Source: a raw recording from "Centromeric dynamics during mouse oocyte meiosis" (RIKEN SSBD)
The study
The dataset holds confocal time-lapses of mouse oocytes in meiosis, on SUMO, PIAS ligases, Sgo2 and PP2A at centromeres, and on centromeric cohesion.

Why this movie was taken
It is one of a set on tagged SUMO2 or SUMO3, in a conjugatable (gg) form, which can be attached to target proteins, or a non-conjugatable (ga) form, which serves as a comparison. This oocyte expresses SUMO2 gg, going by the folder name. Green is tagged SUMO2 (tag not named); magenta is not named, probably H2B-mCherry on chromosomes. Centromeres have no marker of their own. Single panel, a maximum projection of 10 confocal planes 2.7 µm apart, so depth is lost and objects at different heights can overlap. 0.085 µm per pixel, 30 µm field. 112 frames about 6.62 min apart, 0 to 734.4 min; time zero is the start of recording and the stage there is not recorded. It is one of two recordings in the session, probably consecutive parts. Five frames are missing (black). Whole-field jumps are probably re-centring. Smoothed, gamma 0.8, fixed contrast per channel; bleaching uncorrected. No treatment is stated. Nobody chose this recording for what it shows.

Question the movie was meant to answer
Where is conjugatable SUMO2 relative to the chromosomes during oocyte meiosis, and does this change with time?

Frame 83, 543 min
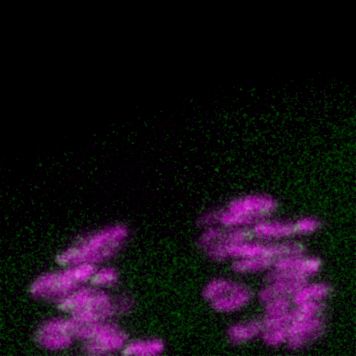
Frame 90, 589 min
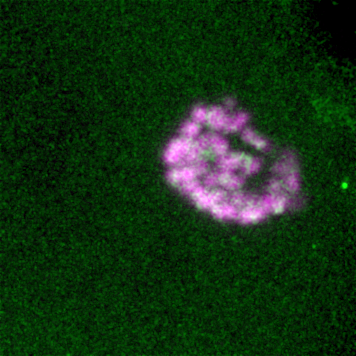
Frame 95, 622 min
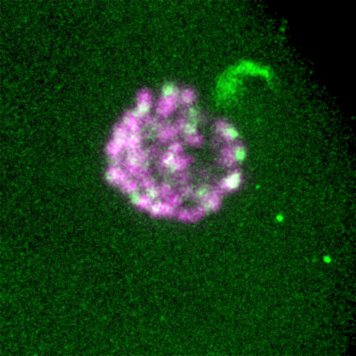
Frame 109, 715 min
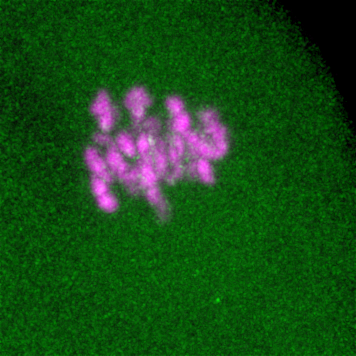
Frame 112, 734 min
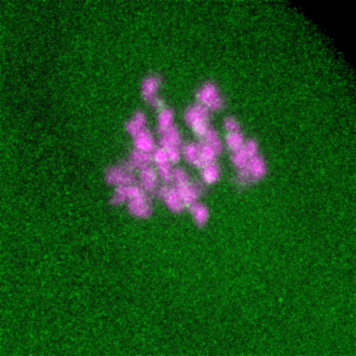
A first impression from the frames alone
SUMO2 condenses into nearly one patch per chromosome between the divisions, then disappears as the chromosomes scatter and align. Frames: the broad SUMO2 coat of telophase I resolves into compact patches from about 602 min. About 17 to 20 can be told apart at 609 to 635 min, fewer at 655 to 668 min, and only traces by 675 to 688 min. The cytoplasmic signal rises while the patches fade, so bleaching or falling expression cannot explain the loss. Established: mouse centromeres lie near chromosome ends, and sister centromeres must stay joined until anaphase II. Inference: SUMO conjugates may gather at pericentromeres in a window of about one hour between the divisions and be removed by proteases or dispersal once kinetochores attach. Centromere identity is not shown.

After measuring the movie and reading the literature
SUMO2 gathers at chromosome spots between egg divisions
In one mouse egg, a protein tag called SUMO2 coats the chromosomes after the first division, then gathers into some 15 to 19 bright spots for about an hour and fades as the chromosomes scatter and line up again; the laboratory that made the movie has very probably published the main part of this.

What could not be tested comes first. There is no centromere marker, no 3D and no second conjugatable oocyte that divides (0 among 4 other movies opened). And the one position test available did not favour chromosome ends: on isolated dyads the brightest SUMO2 point lay in the outer half of the long axis in 2 of 7 objects. The apex of a V-shaped dyad also falls mid-axis, so this does not exclude centromeres, but it does not support them.

The observation itself is real in this 1 oocyte. After homologues part at about 543-550 min, SUMO2 coats the retained chromosomes and follows H2B by 582-589 min (r 0.76-0.80). It then focuses. Strong patches rise from 4 at 589 min to 15 at 635 min and drop to 1 from 681 min, with no false peaks in the cytoplasm. Looser thresholds give up to 19, near the 20 dyads expected, but they also find weaker peaks at other stages and 32-47 in an undivided oocyte, so one patch per chromosome is only compatible. Patches brighten as the rest of the chromosome dims, and the SUMO2/H2B ratio becomes far more uneven, from 1.6 to 5.1. Then SUMO2 on chromosomes falls by 82% between 635 and 688 min, while H2B falls 13% and cytoplasmic SUMO2 rises. Bleaching, defocus and projection do not explain this, though projection affects the count and the apparent position.

A non-conjugatable SUMO3 oocyte passing the same stages has no such peaks in 12 of 12 frames measured. Its channel is noisy, so I added its noise to the SUMO2 frames: 11-15 patches were still found at 635 min. Patches that strong would have been seen, weaker ones not. It is a different paralogue.

The best explanation, about 70%, is conjugation of SUMO2 to proteins at pericentromeres. It leans on number, timing and published work more than on position in this movie. Removal by proteases upon kinetochore attachment is untested; decline begins while dyads are scattered.

The movie very probably belongs to Ding et al. 2018, on a post-anaphase SUMO pathway in centromeric cohesion, which I could not open. The nearest paper opened reports it as showing that SUMO and PIAS are needed for pericentromeric cohesin after anaphase I. Another shows SUMO-2/3 on chromosomes in anaphase I and on arms in metaphase II. What might be left as new is the timing of the loss, in one oocyte at 6.6-min intervals. Sound, ordinary for this dataset, and low in interest as a discovery.

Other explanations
1. SUMO conjugates focused at a non-centromeric chromosome site, or SUMO-rich bodies or overexpression aggregates on chromatin. About 17%. For: brightest points on free dyads mostly mid-axis (5 of 7); extrachromosomal green bodies exist here. Against: patches similar in size, 15-19 in number, appear and vanish together.
2. Free SUMO or tag trapped in compact chromatin. About 5%. Against: ga shows no enrichment, 0 peaks in 12 of 12 frames, and the power check says such patches would be detected. Limit: SUMO3, not SUMO2.
3. Thick or dense chromatin, or overlap in the projection. About 5%. For: H2B at patches is about 1.3-1.5 times the mask median. Against: after dividing SUMO2 by H2B the contrast still grows from 1.6 to 5.1.
4. Defocus, bleaching, scaling or splicing. About 3%. Against: H2B minus 13% while SUMO2 excess falls 82%; cytoplasm rises; fixed contrast.
5. Rising expression. It can feed the coat, since undivided L25 and L14 also gain chromosomal SUMO late; it cannot explain the focusing (L25 ratio contrast stays 1.9-2.2) or the loss.

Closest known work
Nearest opened: PMC12436617 (opened), which reports second-hand Ding et al. 2018 on SUMO and PIAS in pericentromeric cohesin maintenance after anaphase I. Same stage, species and pathway; no SUMO imaging in the passages read. Left as possibly new: only the timing of the fading in prometaphase II, and that may be in Ding et al.
Ding et al. 2018: very probably the same data; no PMC id found, not opened.
PMC11496499 (opened): fixed mouse oocytes, SUMO-2/3 on chromosomes in anaphase I and on arms in metaphase II; no telophase I patches in the passages read.
PMC9194678 (opened): SUMO at peri-centromeric heterochromatin in maturing prophase oocytes; other stage.
PMC8013787 (opened): cohesin deprotection at meiosis II; passages returned are on Rec8 and shugoshin.
PMC8629431 (opened) and PMC7072534 (opened): no match for SUMO.
PMC6679583 and PMC5222697 (abstracts only): SUMO in C. elegans oocyte meiosis; different structures.

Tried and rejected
Difference-of-Gaussians peaks: 20-36 at nearly every stage, not discriminating, dropped. h=25 count: also gives 8-15 before and 7-15 after the patch stage and 32-47 in L25, so not evidence of one patch per chromosome by itself. Noise-scaled 6 sd count: 13-17 at frames 93-101 and 0 in ga, but 21 in metaphase I of L25 and 12 in its first frame, where cytoplasm is dim. Patch at dyad ends: 2 of 7, not supported. In noisy L14 the fixed-threshold counts are matched by many background peaks (24-36 at h=25), so not usable. In ga at fixed thresholds chromosome peaks (13-34 at h=25) are noise, with 14-55 in the cytoplasm.
Could processing create it? Projection can merge or hide patches and shift their apparent place on a dyad; smoothing sets a floor to patch size; saturation flattens the peaks. None of these would make SUMO2 patches rise and fall against a steady H2B under fixed contrast. Frame 108 is black and was not used; the frames 92-107 used are consecutive. The fifth movie slot was left unused since the remaining unopened recordings are the 132-min ones, and L22 of the same part shows prophase exit.

